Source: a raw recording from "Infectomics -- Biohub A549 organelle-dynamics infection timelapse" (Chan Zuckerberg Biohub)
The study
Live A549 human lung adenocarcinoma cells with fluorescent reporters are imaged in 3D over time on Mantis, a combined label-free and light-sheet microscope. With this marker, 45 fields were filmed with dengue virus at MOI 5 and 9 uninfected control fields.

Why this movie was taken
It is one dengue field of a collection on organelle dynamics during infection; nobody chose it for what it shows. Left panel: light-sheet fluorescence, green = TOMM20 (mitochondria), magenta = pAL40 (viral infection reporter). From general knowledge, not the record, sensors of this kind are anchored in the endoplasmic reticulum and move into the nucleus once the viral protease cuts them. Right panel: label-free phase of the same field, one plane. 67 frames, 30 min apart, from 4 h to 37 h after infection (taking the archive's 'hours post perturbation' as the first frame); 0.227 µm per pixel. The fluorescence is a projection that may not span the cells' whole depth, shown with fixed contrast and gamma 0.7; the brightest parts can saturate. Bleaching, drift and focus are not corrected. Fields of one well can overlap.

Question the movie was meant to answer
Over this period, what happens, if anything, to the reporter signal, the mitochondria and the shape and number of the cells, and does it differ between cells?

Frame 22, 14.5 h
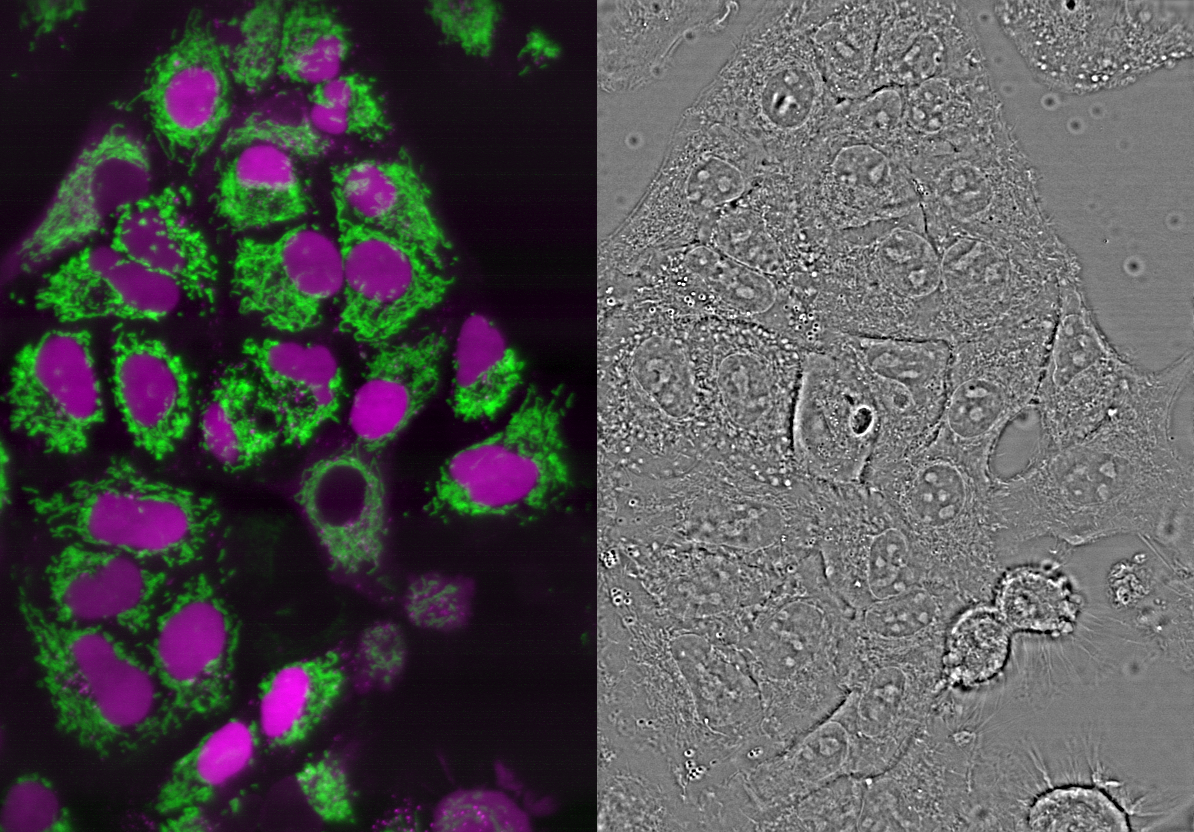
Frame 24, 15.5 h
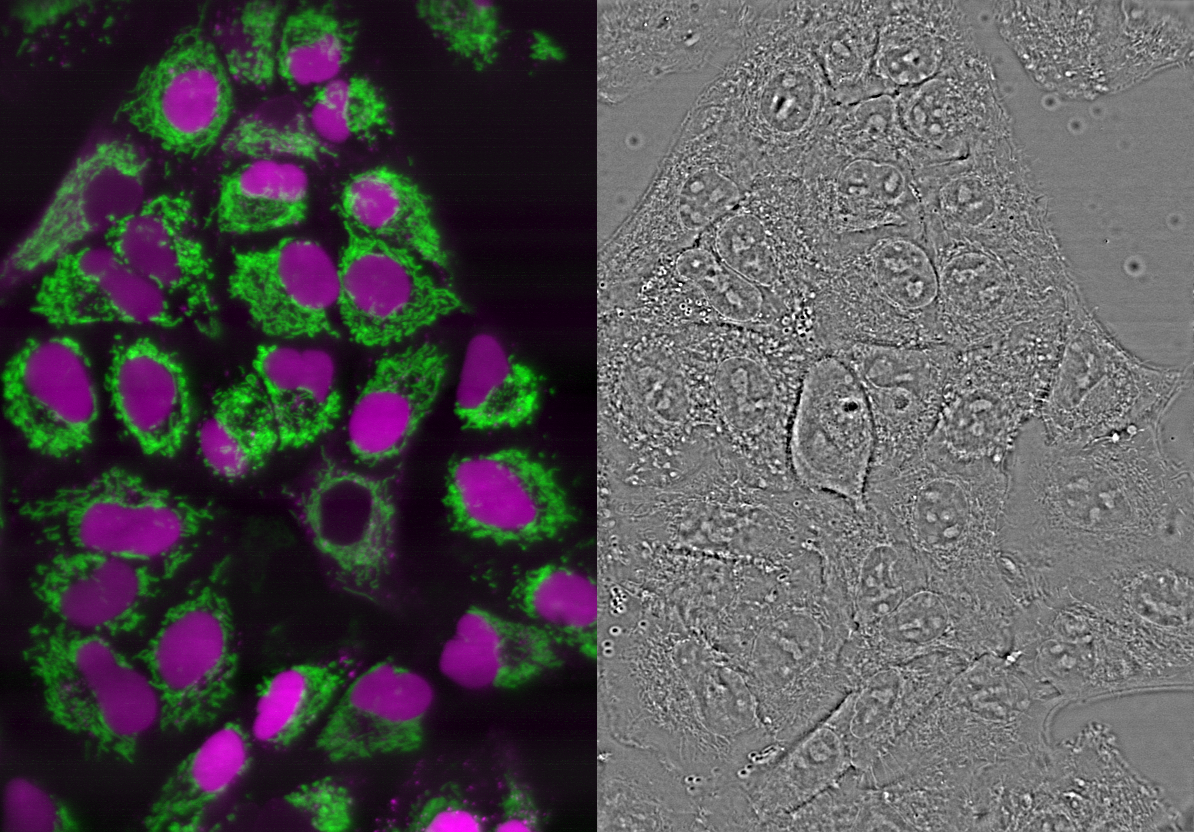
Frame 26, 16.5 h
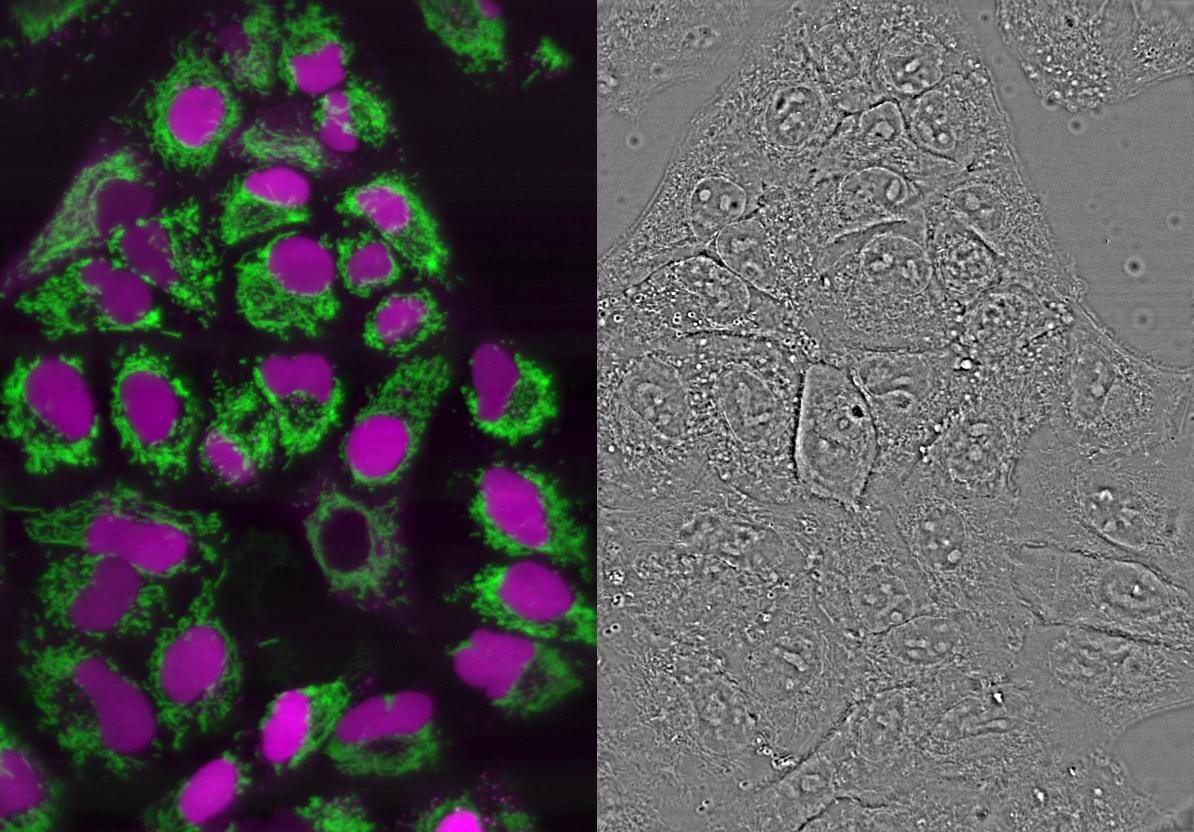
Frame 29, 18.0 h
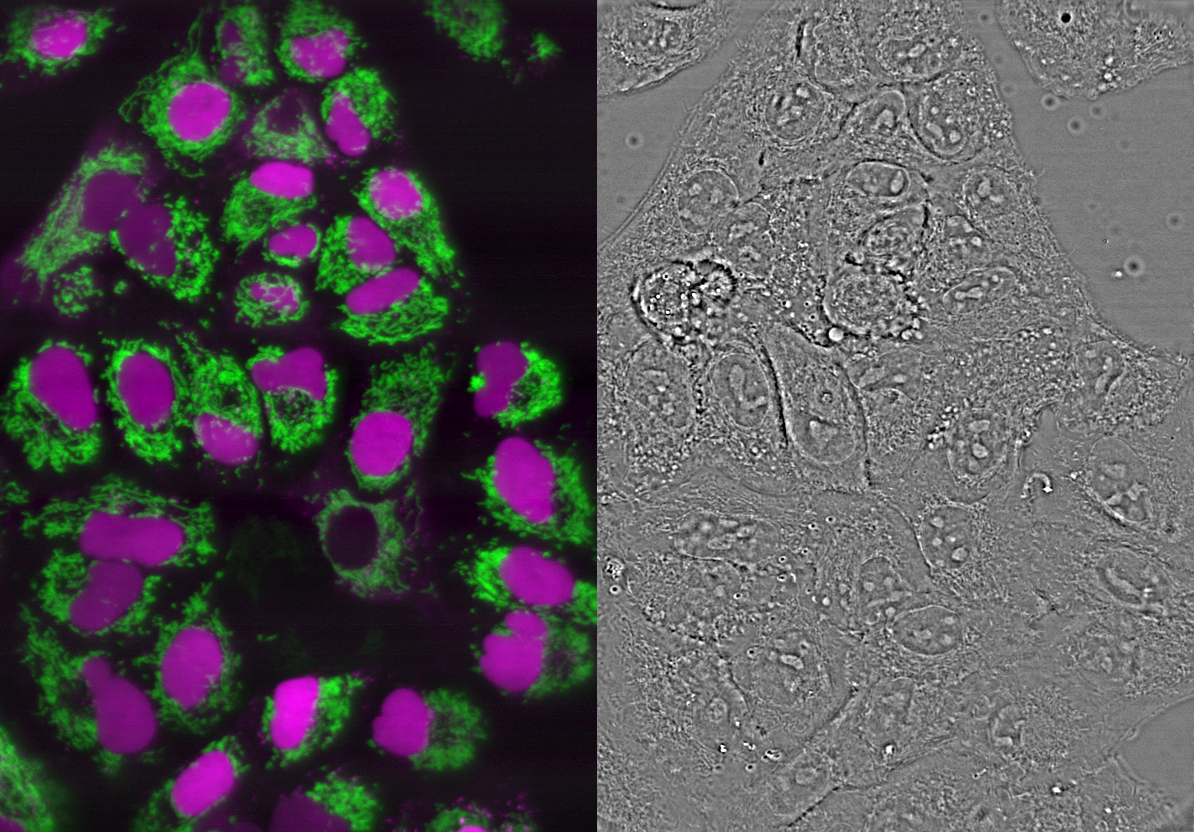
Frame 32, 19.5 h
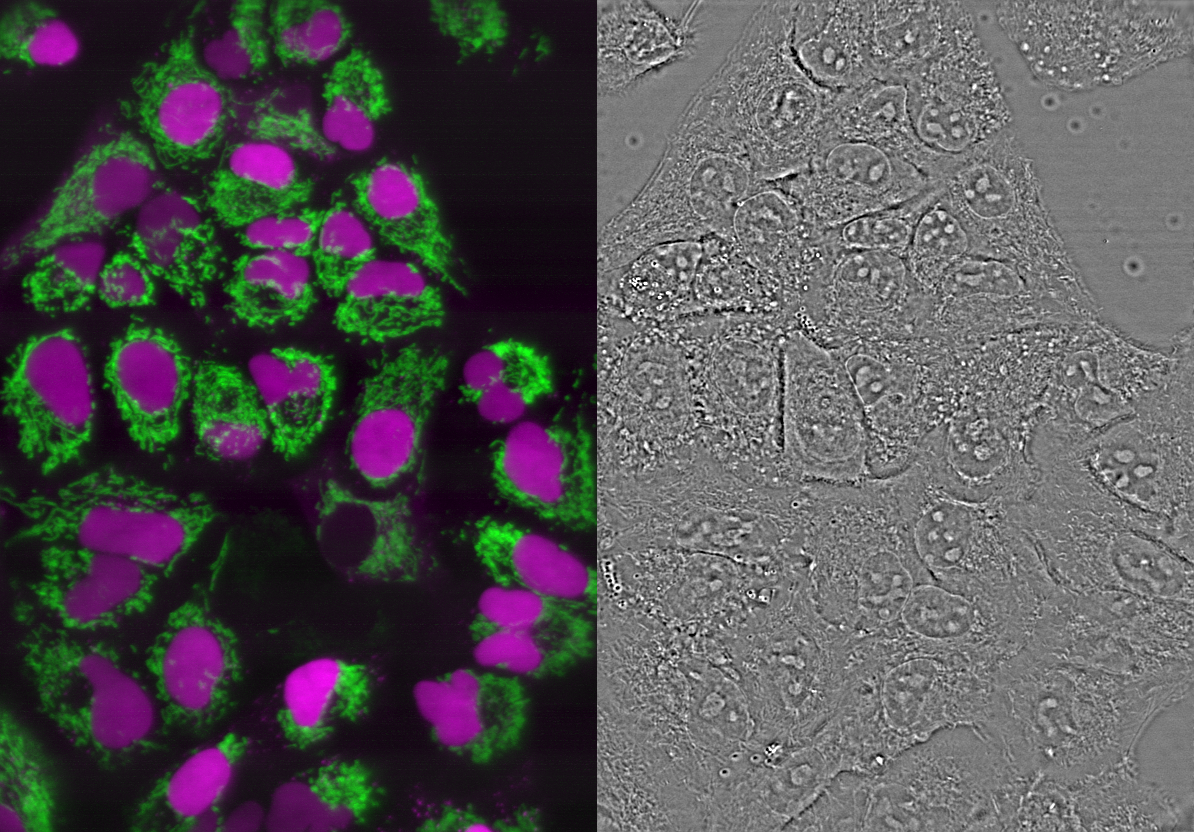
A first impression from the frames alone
Sister cells die almost together 17 h after birth, while another sister pair splits in fate. By eye, the two lower-right daughters stay side by side from 15.0 h to 30.5 h. They then collapse one after the other: one is a blebbing mass at 31.0 h, and the other compacts at 31.5 to 33.0 h. The earlier notes treat them only as neighbours. Equally bright neighbours survive, so a shared lineage state (inherited viral load or death-pathway protein levels) could set death time better than reporter brightness does. In other systems, sister cells are known to have correlated apoptosis timing that fades with age. In the second pair, one sister dies near 29.5 h and the other survives to 37 h, so any concordance is partial. A local effect, with one dying cell triggering its neighbour, would look the same.

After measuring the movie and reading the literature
Two dengue-infected sister cells die 1.5 hours apart
Two daughters of one dengue-infected lung cell died 1 to 1.5 hours apart about 16 to 17 hours after birth, but only 2 of the 9 sister pairs with a death in three films clearly did so, and unrelated cells often died just as close in time, so shared ancestry is not shown to set when a cell dies.

First, what is missing: the claim needs sisters compared with adjacent non-sisters matched for reporter level, and sisters that have moved apart. Neither test could be run on so few pairs, so no cause is established.

The description itself holds. A reporter-positive cell in the lower right divides at 14.5 h and its daughters stay close together until they die. The lower one blebs and shrinks from 30.5 h, the upper one from 31.5-32 h. Phase texture rises about 3.5-fold and 2.5-fold, and each nucleus loses about half its area. The gap is 1-1.5 h, at an age of 16-17.5 h. The comparison pair, born at 9 h, splits: one sister collapses at 29.5 h and the other is intact at 37 h.

Death in this field comes late and in a burst. Nine of about ten deaths read by eye fall between 29.5 and 36 h, and among those nine, 13 of 35 non-sister pairs are also within 1.5 h. A non-sister about 54 µm away collapses in the same frame as the upper sister. One gap of 1.5 h is therefore unremarkable.

I scored 19 sister pairs in this field and in two dengue fields from other wells. Nine had a death. Two of the nine were close: this pair and one in well B3, read by eye as 0.5 h apart at about 17 h of age, though its phase measurement is weak. Five were more than 1.5 h apart, one of them (an apparent 13.5 h) resting on an uncertain early death near the field edge. Two were split but undecided because filming ended. Shuffling fates within fields expects 0.43 close pairs against two seen (p = 0.06), a hint only: it was done after the fact, from single-reader scores, and ignores birth times. Counting an ambiguous A3 case gives 0.007; dropping the weak B3 pair leaves 1 of 8.

Even a real excess would not prove inheritance. Both close pairs were touching or nearly so, and a shared local environment, or one dying cell provoking the next, predicts the same. The projection could hide a nucleus out of depth, but the main pair also blebs in single-plane phase, so it is not a projection effect. The one uninfected movie opened showed no deaths on its overview sheet.

No paper accompanies the record. The nearest one opened, PMC6303304, reports correlated sister death times in drug-treated leukaemia cells; an abstract on TRAIL reports a non-heritable response (PMC6848270). What is left as new is a dengue example, one firm pair and one weaker, with an unproven lineage reading.

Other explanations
1. Inherited shared state (viral load, death-pathway proteins, same age). For: 2 of 9 pairs close, in two wells, both at 16-17 h of age; p = 0.06, or 0.007 if an ambiguous A3 pair is counted. Against: 5 of 9 pairs more than 1.5 h apart. About 25%; cause untested.
2. Local triggering or shared micro-environment. For: both close pairs were touching or nearly so. Against: other direct neighbours survive. Not separable from rival 1; about 15% as main cause. The closest non-sister case (13 µm) involves the unconfirmed death of cell 26, so it is not used as support.
3. Wrong lineage. Rejected; the pair is continuously visible.
4. Imaging artefact. Unlikely for the main pair: blebbing in single-plane phase and nuclear shrinkage in fluorescence occur together in individual cells. The projection, which may miss part of the depth, could make a nucleus vanish without death; this matters for the apparent 21 h death in the 13.5 h pair and for A3 pair 49/54, not for the main pair. The 30-min sampling limits each gap to about 0.5 h.

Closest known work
PMC6303304 (opened, keyword passages only) is the nearest: leukaemia cells given vincristine in micro-trenches; 'we find the time-to-death of sister cells to be strongly correlated in the unsynchronized population'. Same: sister death times compared by live imaging. Differs: drug, suspension cells, many pairs. Left as new: one or two dengue-infected A549 pairs, without proof of correlation.
PMC5785974 (abstract only): mitochondrial content modulates TRAIL death fate and time in HeLa; a candidate shared state. No virus.
PMC6848270 (abstract only): TRAIL response reported as non-heritable; a counter-example.
PMC9640912 (abstract only): dual reporter of dengue infection and ER in live single cells; no sister comparison in the abstract.
PMC5618009 and PMC8024479 (search openings only): reviews of flavivirus apoptosis.
PMC2858974 (sister death times under TRAIL, recalled from memory) was not in the open collection, so a lead only.

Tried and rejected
A phase-texture detector at low thresholds flooded with false events, so texture was used only on tracked cells.
A3 pair 49/54 (born f32) loses both nuclei at f49 but leaves one blebbing mass, with flat phase (20-28) where 54 was. It could be one binucleate cell, so it was left out of the main count.
Main-movie pair 0/36 (born f16-17) seems to die at about 21 h and 34.5 h. The second is firm (texture 37 to 65 at f62); the first rests on a lost nucleus plus debris at f35 near the field edge.
B3 pair 19/47: deaths at f63 and f64 by eye, but texture rose only from 41 to 56 for 47 and showed no clear step for 19, whose track was fragmentary. If this pair is dropped, 1 of 8 remains close.
Cell 26's death is an eye call that the texture did not confirm.
Close-up checks returned no images (picture limit), and the A4 sheets were not shown. Pairs scored both alive, births, and untracked deaths are single-reader eye calls, censored at 37 h.
An earlier draft said 18 pairs; the list in a check has 19.

